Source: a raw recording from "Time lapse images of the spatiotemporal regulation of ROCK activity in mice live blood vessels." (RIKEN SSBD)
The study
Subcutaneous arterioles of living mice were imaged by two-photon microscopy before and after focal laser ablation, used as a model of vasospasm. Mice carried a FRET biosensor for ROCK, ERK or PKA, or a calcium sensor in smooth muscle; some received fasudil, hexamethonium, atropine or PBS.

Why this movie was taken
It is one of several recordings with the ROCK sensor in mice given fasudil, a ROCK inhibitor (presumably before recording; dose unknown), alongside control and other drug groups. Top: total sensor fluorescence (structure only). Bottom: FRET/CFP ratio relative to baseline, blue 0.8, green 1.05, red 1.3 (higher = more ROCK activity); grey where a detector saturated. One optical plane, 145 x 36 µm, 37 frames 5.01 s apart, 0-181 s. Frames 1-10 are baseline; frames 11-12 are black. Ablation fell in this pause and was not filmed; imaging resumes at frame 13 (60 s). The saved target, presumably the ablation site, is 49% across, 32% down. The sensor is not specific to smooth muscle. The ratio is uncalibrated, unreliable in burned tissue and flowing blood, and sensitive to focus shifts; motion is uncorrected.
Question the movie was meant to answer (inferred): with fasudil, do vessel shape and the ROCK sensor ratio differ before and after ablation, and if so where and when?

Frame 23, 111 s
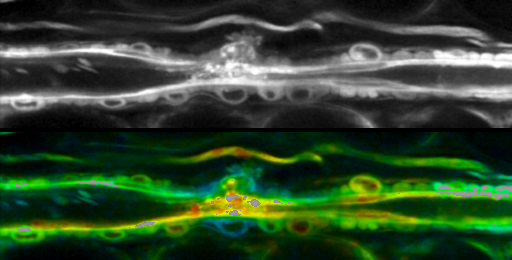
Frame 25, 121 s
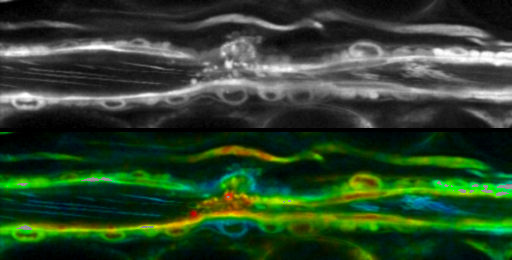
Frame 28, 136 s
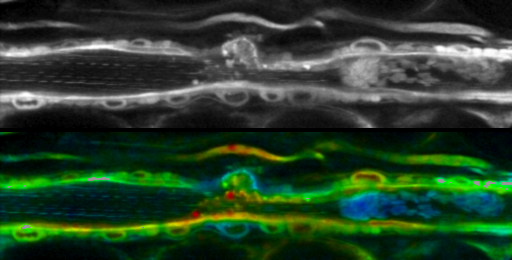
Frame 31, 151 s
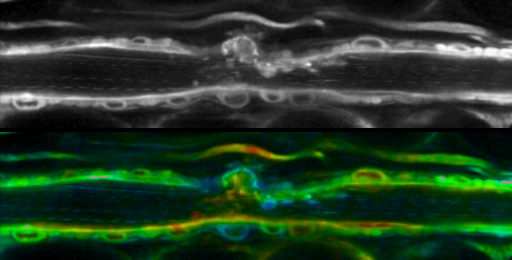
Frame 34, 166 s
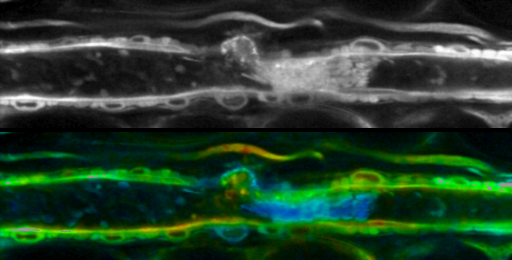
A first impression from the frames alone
Two kinds of lumen material with opposite ratios: high-reading beads at the injury, low-reading clumps beyond it. Seen: from about 96 s beads at the lumen-facing edge of the injury read near the top of the scale, while clumps beyond the neck at 131-166 s read near the bottom. Both are visible together in several frames. Established: haemostatic plugs commonly have a strongly activated core and a loosely held, less activated shell. Inference: the beads may be activated platelets or wall-cell fragments and the clumps fresh platelets or trapped blood cells. Laser-altered fluorescence, brightness differences or motion could produce the same split.

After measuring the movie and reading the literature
Specks at wound read high, nearby clumps low
After a laser wound in one mouse arteriole, small specks at the wound read high on a ROCK sensor while clumps just beyond it read low; the difference probably reflects damaged wall material against blood cells, though nothing was labelled to prove it, and it does not show two levels of clot activation.

Not tested, and not testable here: what the cells are, and whether laser damage changed bead fluorescence. No platelet or wall label, spectrum or sensor-dead control exists in these movies.

What is seen is a real split. In one fasudil-treated arteriole, lumen-facing beads at the wound read above 1.0 in 69 of 78 detections at frames 24-32, but in only 8 of 17 at frames 33-34. Clumps beyond the neck read 0.86-0.92 at frames 28-34. At matched brightness the gap is about 0.3. Moving upstream cells and settled clumps are both low, so speed is not the cause. The movie is a hue-coded, spatially smoothed, one-plane copy of the raw data. Smoothing mixes small beads with their surroundings, and saturation may bias beads up to frame 24. These could shift values but are unlikely to create the brightness-matched gap.

The proposed activated-core and less-active-shell reading is not supported. As a group the beads do not exceed the facing wall: 36 of 78 detections do, and 8 by more than 0.05. Of ten beads at frame 25, seven match positions at frame 22, before obvious flow through the neck (shifted null 2.3, p<0.001). This favours material already at the wound. Against it, frame-27 beads match frames 19-23 no better than chance (3-4 of 10), so only part can be called in-place fragments.

The clumps are near circulating cells: 0.877-0.89 against about 0.92 upstream. Against a simple match, upstream cells read 0.98-1.01 at frames 18-24 and right-lumen objects 0.96-1.00 at frames 32-35. Origin of tissue is therefore the best account at about 60%, with altered bead fluorescence at about 25%.

Repetition is limited. One of five other movies shows the split clearly: in fasudil 10d one bead reads 1.10-1.15 and the plug core 0.86-0.89. A control is partial: a wall bead reads 1.05-1.12, but a bead within the aggregate only 0.92-1.06, and its aggregates lie below a background-mixed streak mask. Hexamethonium has a low, dim plug; atropine is mixed; fasudil 8b has no obvious clump.

The record warns about blood and burned tissue; the source paper was not found. The nearest paper opened, PMC7383902, describes ERK and PKA FRET activation in mouse platelet thrombi. What is left is only a ROCK-sensor example with unlabelled cells: early aggregates read low in two fasudil movies and one control. Platelet labels and a test of sensor response in platelets would be needed to interpret that.

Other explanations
1. Burned debris, altered spectra, autofluorescence or unequal donor/acceptor damage as the main cause of high bead values: about 25%. For: beads lie at the laser target, emerge from partly saturated tissue and dim with time; bead ratio correlates weakly with brightness (r=0.38). Against: uninjured fibre and wall reach similar ratios; the bleb at the same wound reads 1.06-1.11. Not testable without spectra.

2. Activated platelet core (beads) and less activated shell (clumps): about 10%. For: high material at the wound, low material beyond; a known plug layout. Against: 7 of 10 beads at frame 25 match positions from frame 22 before obvious flow; clumps do not wrap the beads; the control's bead inside an aggregate reads only 0.92-1.06. Not excluded, as no cell is labelled and frame-27 positions do not persist.

3. Brightness, motion or display artefact as the whole split: about 5%. Matched brightness and the low reading of both settled and moving cells speak against it. Background, focus and smoothing do affect small beads, dim cells and the late rise.

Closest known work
Nearest opened: PMC7383902 (passages read), a review describing Hiratsuka et al.: FRET mice show ERK and, almost simultaneously, PKA activated in platelets during thrombus formation, ERK at the core of contracting aggregates. Same: kinase FRET in platelet aggregates in live mice. Different: not ROCK, no wall fragments. The primary paper was searched for but not opened.

PMC4565127 (whole abstract read): cGMP FRET rises in platelets during arteriolar thrombus growth; different signal and mechanical injury.

PMC7664321 (passages read): reviews the high P-selectin core and looser shell; basis of the first reader's analogy.

PMC3865301 (passages read): ROCK1-deficient platelets aggregate normally to collagen; no live ROCK imaging.

PMC9722793 (one Methods passage read): same excitation, different sensor.

PMC11548655: not opened (abstract), ROCK sensor in cultured cells.

Left as new: only a ROCK-sensor reading of such material, with unlabelled cells.

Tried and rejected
- Brightness as sole cause: rejected, gap about 0.3 at matched grey levels.
- Motion as sole cause: unlikely; settled clump and moving upstream cells are both low.
- My earlier wording that most beads kept their positions to frame 27: withdrawn; 4 of 10 from frames 21-23, not above chance.
- My earlier control bead count: narrowed. The window in a check read 0.92-0.955 in 5 of 9 post-injury frames because it picked other bright points; retracked by listing maxima.
- Free-cell masks in 10d (0.97-1.06) and the control (about 1.0), a check, include background; per-cell segmentation was done for 10d only (7-8 cells per frame; one frame median 0.945) and for main. Not done for the control.
- Rise of clump ratio after frame 35: not claimed.

